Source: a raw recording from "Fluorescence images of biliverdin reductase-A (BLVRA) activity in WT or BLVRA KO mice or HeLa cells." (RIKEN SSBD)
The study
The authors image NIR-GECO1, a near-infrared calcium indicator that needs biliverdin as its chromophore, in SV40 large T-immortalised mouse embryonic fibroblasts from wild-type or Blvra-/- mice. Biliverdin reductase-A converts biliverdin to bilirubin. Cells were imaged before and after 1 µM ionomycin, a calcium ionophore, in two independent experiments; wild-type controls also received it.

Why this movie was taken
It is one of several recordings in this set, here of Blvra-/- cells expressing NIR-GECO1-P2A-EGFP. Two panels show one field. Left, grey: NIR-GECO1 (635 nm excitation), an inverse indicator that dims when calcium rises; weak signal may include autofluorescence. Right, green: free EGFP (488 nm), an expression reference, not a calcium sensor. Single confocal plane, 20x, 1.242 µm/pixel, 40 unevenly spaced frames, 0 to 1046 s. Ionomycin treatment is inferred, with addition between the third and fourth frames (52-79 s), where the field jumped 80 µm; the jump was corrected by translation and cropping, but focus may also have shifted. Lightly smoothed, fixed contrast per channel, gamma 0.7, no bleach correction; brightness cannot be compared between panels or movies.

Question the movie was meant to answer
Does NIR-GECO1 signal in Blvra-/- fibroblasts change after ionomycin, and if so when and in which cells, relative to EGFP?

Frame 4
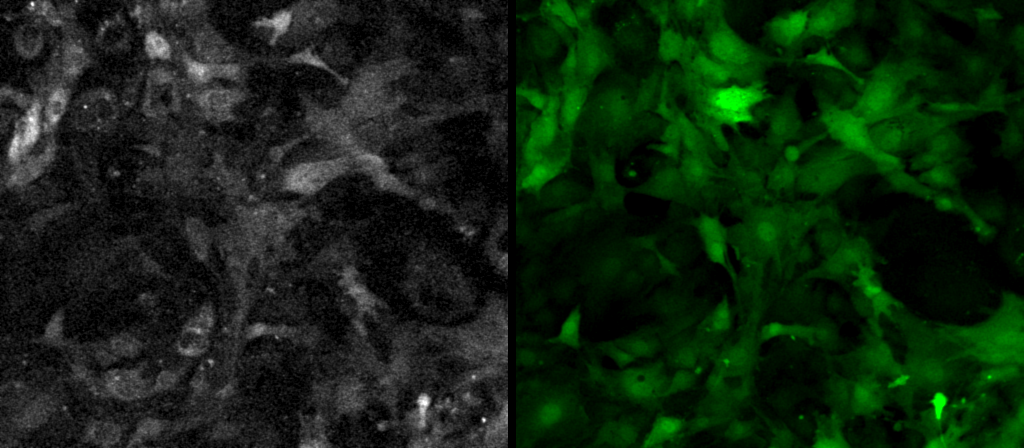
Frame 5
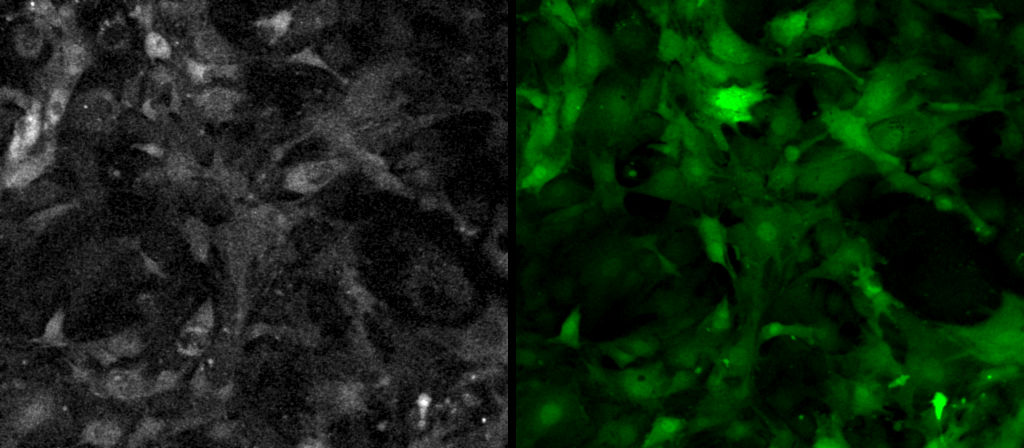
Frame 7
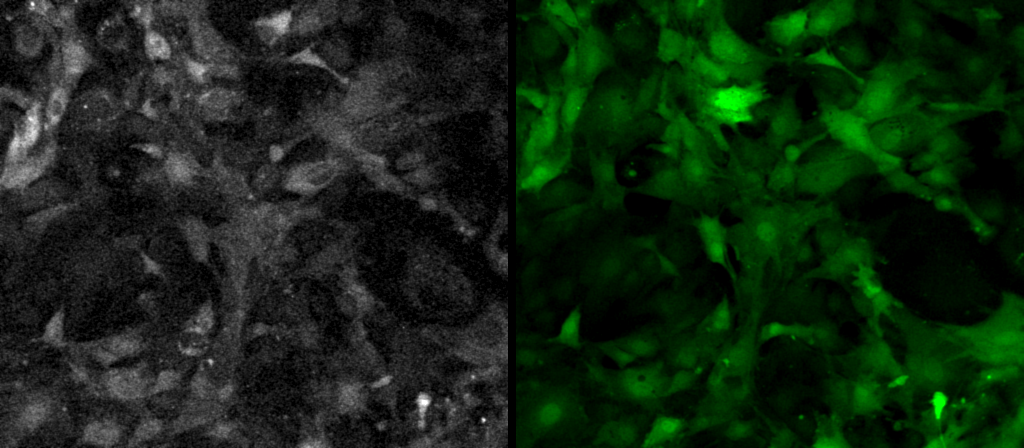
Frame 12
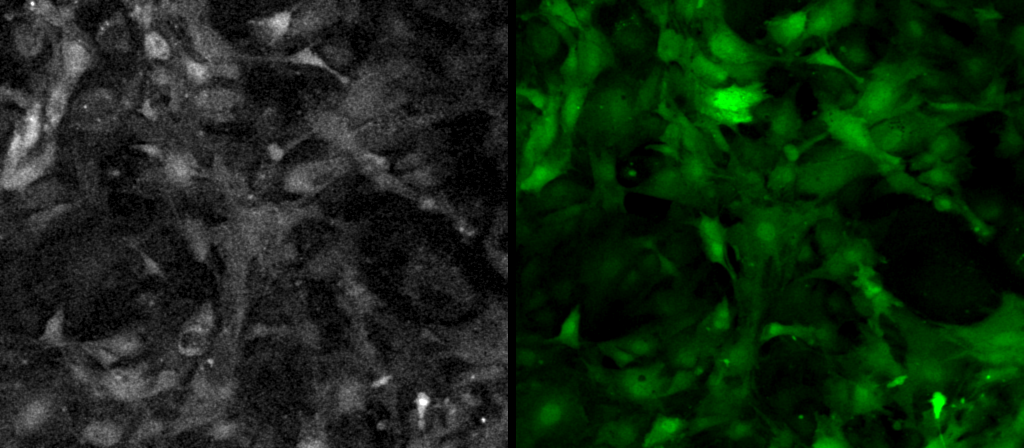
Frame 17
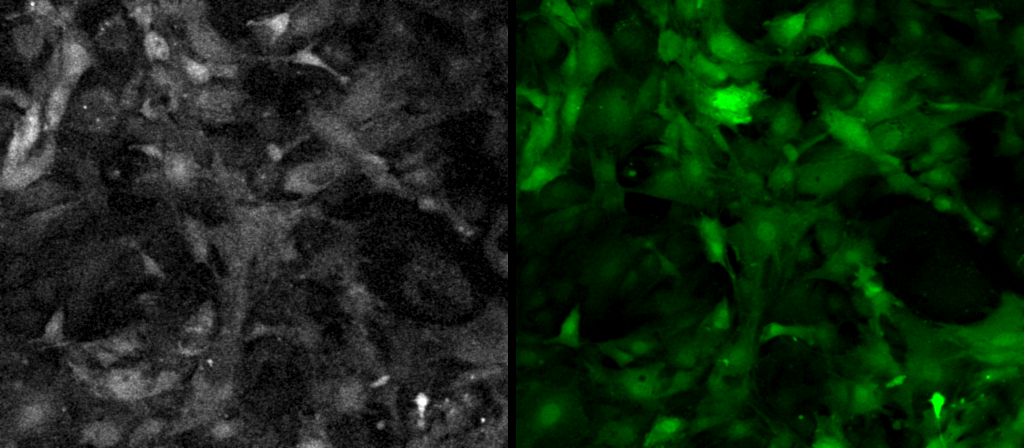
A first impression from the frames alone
Nuclear NIR-GECO1 stays quenched for the rest of the movie while the same cell's cytoplasm keeps over half its signal. Seen: the nucleus drops to about 30% by 107 s and is still near a third at the end, the cytoplasm keeps about 55-65%, and EGFP is even across both. Known: calcium normally passes through nuclear pores, so a difference lasting 16 minutes is not expected from free calcium alone. Inference: the cytoplasm may hold a calcium-insensitive fraction, such as autofluorescent organelles, sensor caught in vesicles or an overlapping cell. A true nuclear calcium difference or poorer sensor recovery in the nucleus is less likely.

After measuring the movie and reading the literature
Part of a sensor's cytoplasmic glow ignores calcium
In one mouse fibroblast, and in a minority of others, a near-infrared calcium sensor dims more in the nucleus than in the surrounding cytoplasm after an ionophore, probably because part of the cytoplasmic light does not respond to calcium; what that part is was not tested.

After the inferred ionomycin addition, one tapered fibroblast develops a dark nucleus in the NIR-GECO1 channel that was not visible before. The nucleus falls to 0.33 of its start and two cytoplasmic regions to 0.59 and 0.53; a third, at the upper edge, falls to about 0.4. EGFP stays even. The contrast lasts to the end but narrows, as the nucleus recovers to 0.45.

Such cells are uncommon. Among 313 EGFP-picked spots in five movies, chosen blind to NIR, 12 show a contrast below 0.65, and random positions give a similar share in most movies. Clear hand-picked examples exist in both other knockout movies, and nucleus-sparing residual signal is seen in both wild-type movies. One knockout example had disappeared by the end of the movie.

The cause is untested: there is no saturating-calcium calibration, sensor-free control or z-stack. Three measurements bear on it. First, timing. If the nucleus simply reached higher calcium, a simple sensor model has it 0.2-0.3 of its drop ahead in mid-rise. In BVRAKO2 three of four cells show no lead and the fourth the opposite, which favours a shared calcium rise and a fixed non-responding part in the cytoplasm. Second, space. If the residue were extra light, the image before addition should contain it in full (a=1); if evenly spread sensor merely responded unequally, not at all (a=0). The index cell gives 0.61 [0.49,0.70]; six of nine cells lie between 0.39 and 0.80, two near 0, one is uninformative. Pure additive light is therefore not enough, and unresponsive cytoplasmic sensor or a real compartment difference may contribute. Third, weak-EGFP cells. In WT2 two such cells keep all their perinuclear signal once focus is corrected by EGFP (0.97-1.05) while bright neighbours fall to 0.14-0.17; in WT3 two others fall to 0.57-0.66, and in the main movie three of four regions hold and one falls. Late recovery also differs between compartments in three of nine cells, and the index residue is 2-5 times that of EGFP-negative cells in its field. These count against the simplest version.

The first reader's inference of a calcium-insensitive cytoplasmic fraction is thus favoured, at about 0.65, without its identity. A true nuclear calcium difference keeps about 0.2.

The data are single planes; blur would weaken the contrast rather than create it. The likely source paper reports only a whole-cell drop of about 50% in the passages read. The nearest opened paper, PMC8467696, already warns of calcium-independent nucleus/cytosol differences; new here are only examples with NIR-GECO1 in fibroblasts.

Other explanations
1. Lasting nucleus-cytosol calcium difference, or different sensor affinity/environment: 0.22. For: a about 0 in 2 of 9 cells, drop per EGFP about 2x larger in nucleus in 2 BVRAKO2 cells, unequal late recovery in 3 of 9. Against: no nuclear lead in mid-rise in 4 of 4 BVRAKO2 cells, under a simple model only; published nuclear and cytosolic calcium similar in HeLa and freely exchanging in neurons.
2. Overlapping cell over the cytoplasm only: 0.07, not testable without z. For: crowded layer. Against: residue follows this cell's outline with a nucleus-shaped hole.
3. Focus, drift, bleaching or display artefact: 0.03. Against: index-cell EGFP 0.95-1.0 in both main regions early, drift at most 0.25 px, no saturation.
4. Sensor leaving the nucleus: 0.03. EGFP cannot exclude it; cytoplasm falls simultaneously.

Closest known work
Nearest opened: PMC8467696 (passages). Same: compares nuclear and cytosolic calcium and warns of calcium-independent nucleus/cytosol fluorescence differences and dye trapped in ER. Differs: targeted FRET probe in HeLa; warning mainly about chemical dyes. Left as new: only examples of such a pitfall with NIR-GECO1 in fibroblasts.
PMC10511041 (opened, passages): same assay, whole-cell ~50% drop, no compartment comparison found.
PMC1950097 (opened, passages): free calcium passage at the neuronal nuclear envelope; pixel-by-pixel calibration against artefacts.
PMC7723245, PMC9277108 (opened, passages): NIR-GECO family; nothing found on this residue.
PMC11249248 (not opened; abstract): stained lipofuscin is far-red; a lead only.

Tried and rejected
Universal claim: rejected by blind survey. Pure additive residue: rejected in at least 7 of 9 cells, index included. Pure even sensor with unequal response: rejected in the index cell (a excludes 0). Linear fit of cytoplasm on nucleus over time (r2 0.956): weak because nearly two-level. Texture test: non-decisive. Brightness between genotypes: not comparable. A check's main-movie list used a late-window table by mistake; replaced by a check.

